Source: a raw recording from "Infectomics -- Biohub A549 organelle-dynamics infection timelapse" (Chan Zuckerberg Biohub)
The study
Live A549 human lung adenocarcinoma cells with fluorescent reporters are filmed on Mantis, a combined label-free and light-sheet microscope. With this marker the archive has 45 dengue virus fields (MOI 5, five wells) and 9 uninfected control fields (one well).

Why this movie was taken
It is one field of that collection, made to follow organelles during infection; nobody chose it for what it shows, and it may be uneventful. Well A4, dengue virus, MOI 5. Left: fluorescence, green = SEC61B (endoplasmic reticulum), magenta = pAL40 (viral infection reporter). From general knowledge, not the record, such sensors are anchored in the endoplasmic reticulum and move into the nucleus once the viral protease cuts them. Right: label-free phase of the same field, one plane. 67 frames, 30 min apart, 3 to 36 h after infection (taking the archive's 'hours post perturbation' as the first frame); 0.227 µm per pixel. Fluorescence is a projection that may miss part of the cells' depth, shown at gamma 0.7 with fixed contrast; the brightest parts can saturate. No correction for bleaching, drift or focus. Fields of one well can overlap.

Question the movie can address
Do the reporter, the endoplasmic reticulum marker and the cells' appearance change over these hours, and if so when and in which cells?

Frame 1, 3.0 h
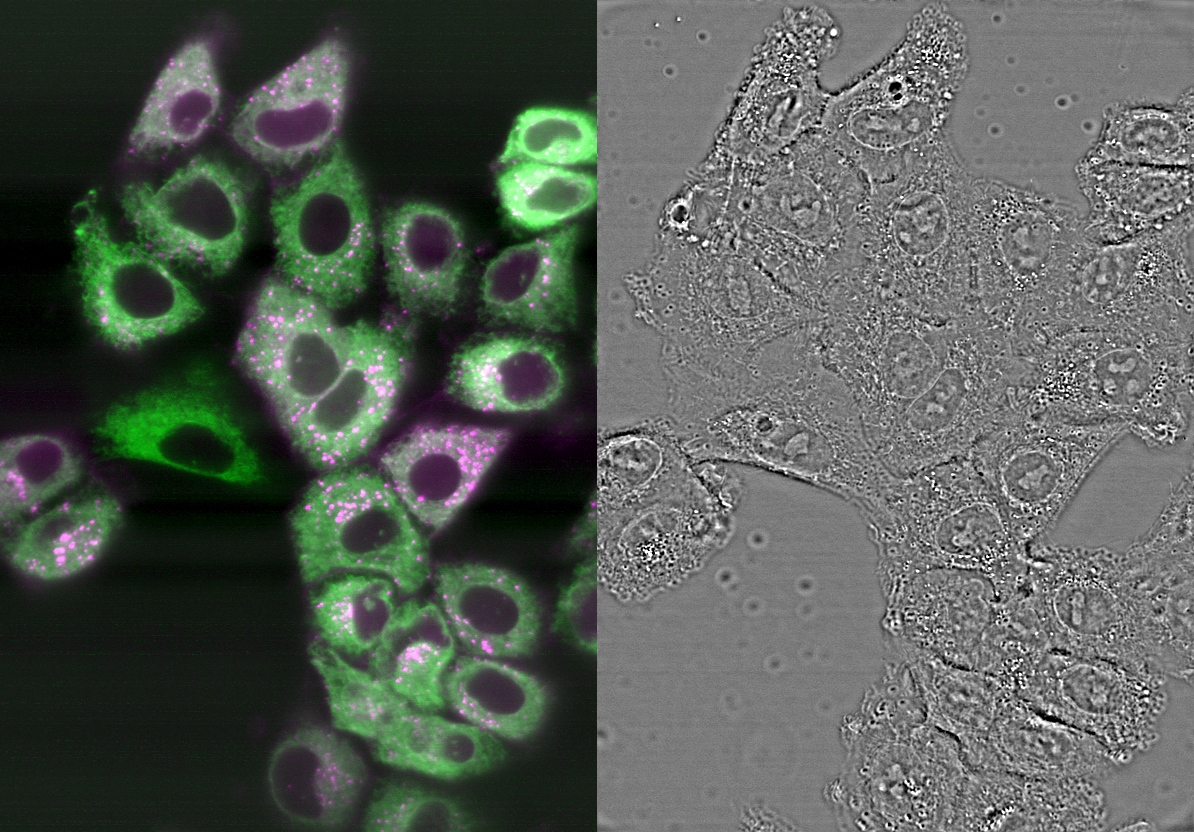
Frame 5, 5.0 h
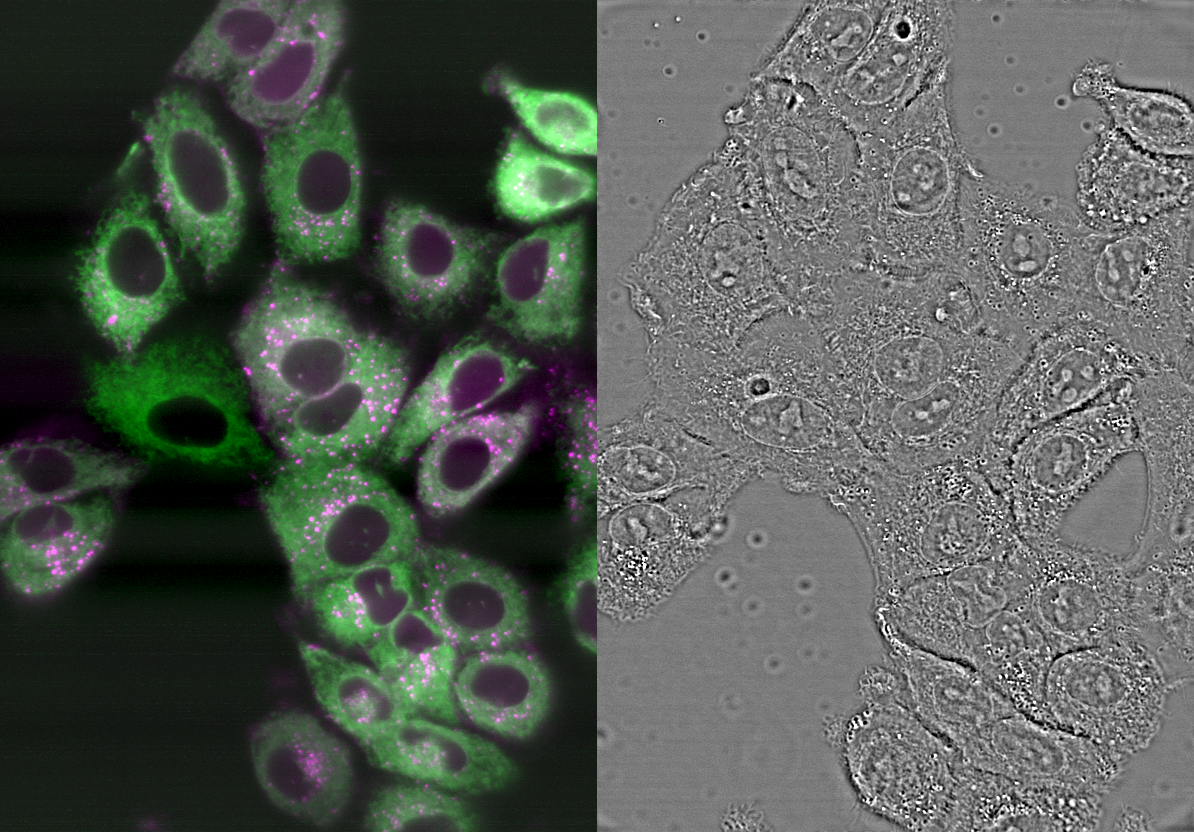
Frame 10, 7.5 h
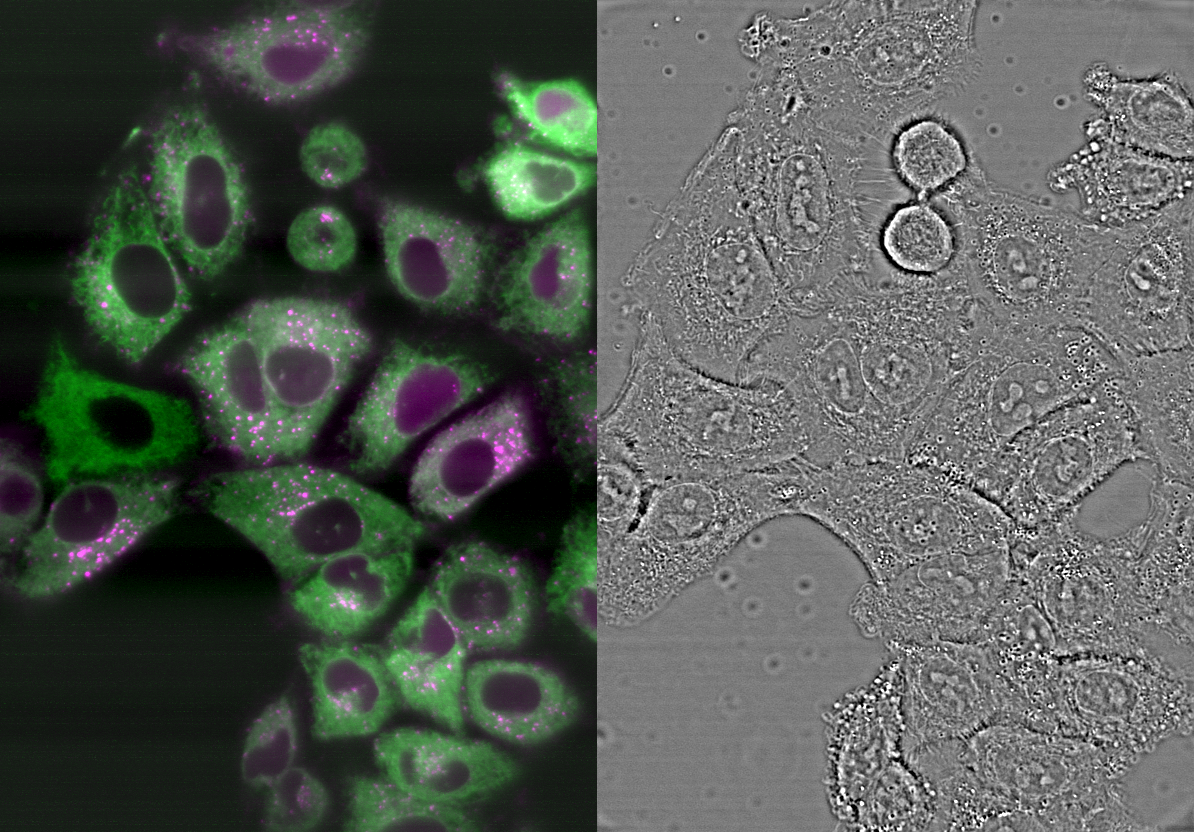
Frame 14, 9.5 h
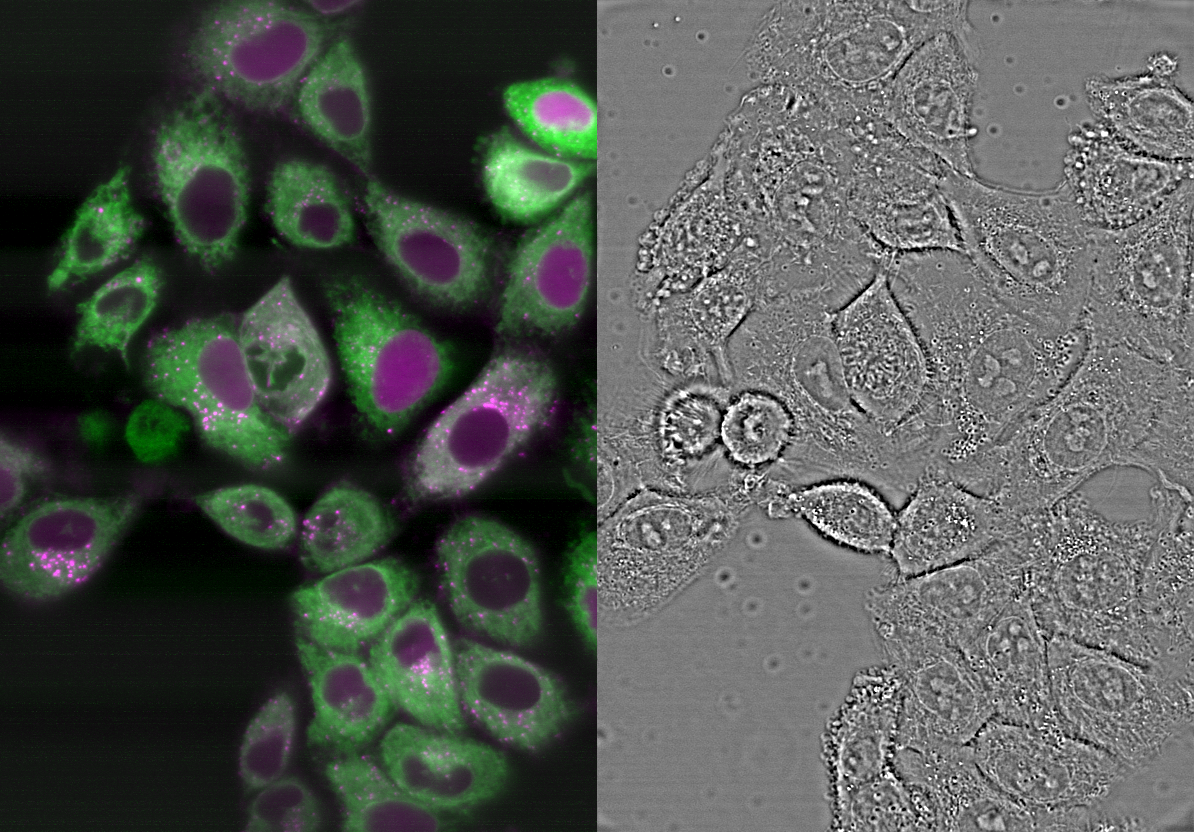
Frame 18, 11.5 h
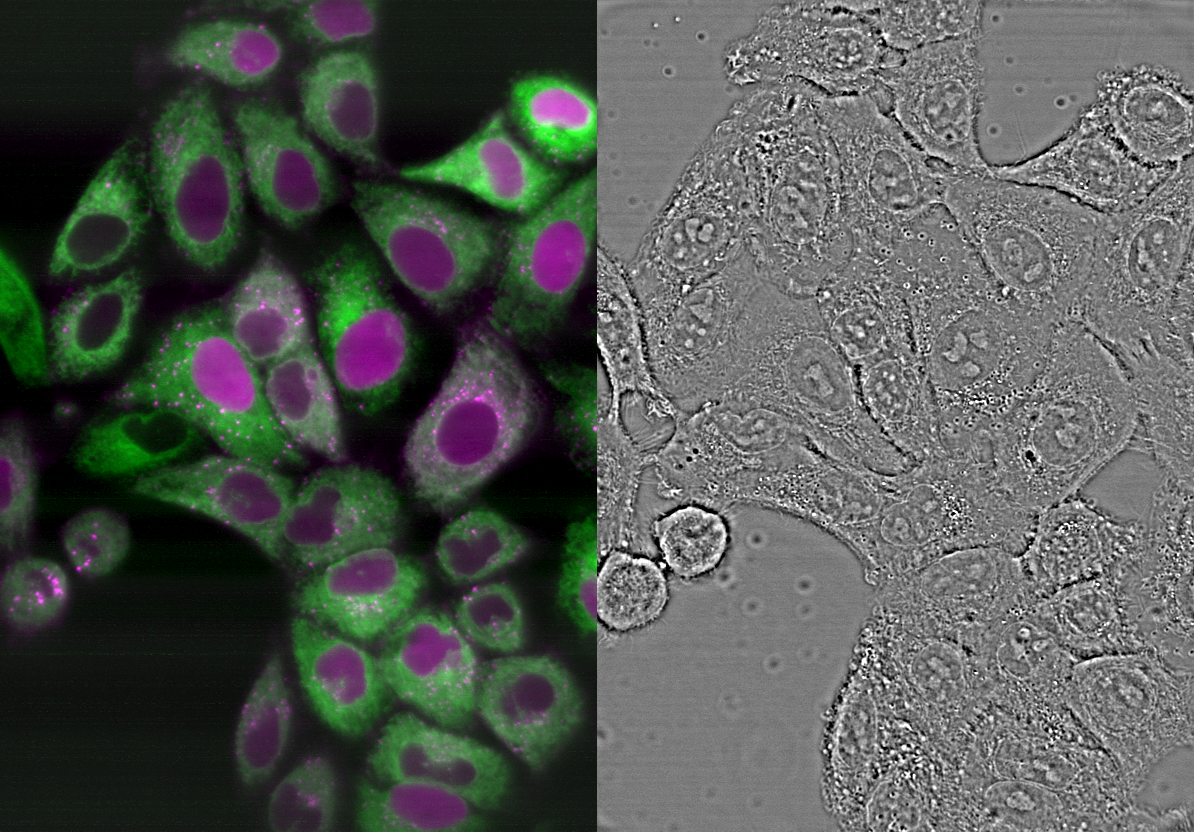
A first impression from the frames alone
One sister keeps reporter out of its nucleus to 36 h while the other converts. Seen: both start dark; the upper fills by about 18.5 h, the lower keeps a dark nucleus and open ER mesh beside positive neighbours, and does not die. It has a similar modest reporter level, so it should be able to report. Inference: it was missed by the virus, cleared or restrained it, or received a protective interferon response. At MOI 5 with infected neighbours its long resistance is notable.

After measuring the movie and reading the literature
One daughter cell stays reporter-negative, its sister converts
In one of the two pairs of sister cells found to differ, one daughter switched on the dengue infection sensor while the other kept it uncut to the end of the film at 36 hours, most simply because that cell was not productively infected in time, which the film cannot test directly.

What could not be tested comes first: no viral stain, interferon readout or true dose is available, so the cause of what follows is inferred.

A dengue protease sensor should sit on the endoplasmic reticulum until viral protease cuts it, then fill the nucleus. In this field about 27 nuclei are filled at 36 h and one reporter-bearing cell, at the left margin, is not.

That cell and its neighbour are true sisters: their mother rounds up at 9.0 h and two daughters are present at 9.5 h, with equal perinuclear reporter. The upper daughter's nucleus climbs steeply after 16.5 h and peaks at 23.5 h at about five times its baseline; the lower never rises in any frame to 36 h. The lower's nucleus/cytoplasm ratio, 0.58-0.76, is like that of uninfected cells (12 of 13 at 0.60-0.88). The sensor stays on its ER and nuclear rim, so there was substrate to cut, although it halves by 36 h.

The projection could hide dim signal or mix cytoplasm above and below into the nucleus, and gamma compresses intensity. It could not produce a sixfold difference in ratio between neighbours in the same frame. Haze could produce the upper sister's small early rise.

Among four other infected movies, B2 has a second discordant pair: born at about 4.5 h, one sister converts between about 25 and 33 h, the other is dark at 36 h. In B3 an edge cell's two daughters stay dark as far as they can be followed, with a measured ratio rising to 0.82. I saw none in A3 or B4. Two of three pairs are thus discordant, which is what rare, independent non-conversion predicts.

The simplest reading is that the lower sister was not productively infected in time. Against it, 3-4 dark cells to about 102 converted nuclei exceed the 0.7% predicted at nominal MOI 5, and the B3 pair fits shared resistance. Interferon protection is not excluded; the converting sister beside it argues against it weakly.

The upper sister's first creep comes 4-5 h after division, shorter than the roughly 8 h reported from exposure. This leaves unequal inheritance of virus open for this pair, but B2 does not fit it.

The nearest opened paper, PMC5850402, already describes surviving A549 cells without translocation in Zika-infected reporter cultures. What is left as new is the sister comparison, in two pairs, with dengue. Observation confirmed; explanation probably ordinary.

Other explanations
1. Mother infected, genomes shared unequally at mitosis: about 12%. For: the upper's signal starts to creep up at about 13-14 h, 4-5 h after division, while published first translocation is about 8-9.5 h after exposure. Against: that rise is small (15 to 21) and may be haze or leak; the mother's nucleus never converts.
2. Interferon-induced or intrinsic resistance, or cleared infection: about 13%. For: excess of dark cells over 0.7%, and the B3 dark pair; A549 cells make an interferon-dependent response to dengue (abstract only). Against: its own sister next to it converts; no transient nuclear signal. Neither excludes it.
3. Reporter failure: about 3%. The sister starts at the same level and its sensor works; the lower keeps substrate. Not excluded without NS3 staining; halved reporter by 36 h could also hide a very late weak conversion.
4. Imaging artefact or mistaken identity: below 2%. Lineage followed at 30 min steps through division, then sampled frames.

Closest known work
Nearest: PMC5850402 (opened): NS4B-NLS-GFP protease reporter in A549, live, Zika at MOI 10; nuclear signal first at 8-9.5 h; describes cells in infected cultures without translocation, which typically do not die. Same: cell line, principle, dark surviving cells. Differs: Zika, and no sister comparison in the passages read. Left as new: only the lineage detail in dengue, 2 discordant pairs.
PMC9640912 (opened): FlavER, ER-anchored NLS reporter in dengue, MOI 10, onset about 8 h, half-maximum about 14 h. Differs: U2OS, 20 h, no dark sisters in the passages read.
PMC5826272 (opened): single-cell RNA in dengue, very wide viral load; zero-read bystanders at 4 and 12 h, none recovered late. Differs: Huh7, no lineage; its lack of late uninfected cells goes against my reading somewhat.
PMC11542551 (opened): A549 and adenovirus, clonal memory of susceptibility over weeks. Differs: would favour alike sisters; 2 discordant pairs refute nothing.

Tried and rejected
Cell without a reporter transgene: rejected, substrate stays at the ER; green-only cells here and in B4 excluded. Conversion then clearance: no nuclear rise in any frame after 10 h.
Measurements that went against the reading: B3 edge cell ratio climbs 0.52, 0.71, 0.82 between 25.5 and 34 h, so it may be a poor outline at the edge or an early conversion, and its 'dark' label is weak. B2's dark cell keeps or gains reporter (cytoplasm 30 to 37) while the lower sister loses half, so the two are not identical. The automated bright-nucleus count found 2 objects at frame 40 and 1 at frame 67 in the uninfected field, just above threshold (23-25 against 18), so faint 'positives' are not reliable. One control ratio is 1.17.
Automatic outlines fail in some frames; a fixed disc was the check. No reliable automated dark-cell count.
Not done: scoring sister pairs that both convert; timing every cell; ER texture measurement; other 40 infected fields. Searches for flavivirus sister discordance or genome partition returned nothing direct.

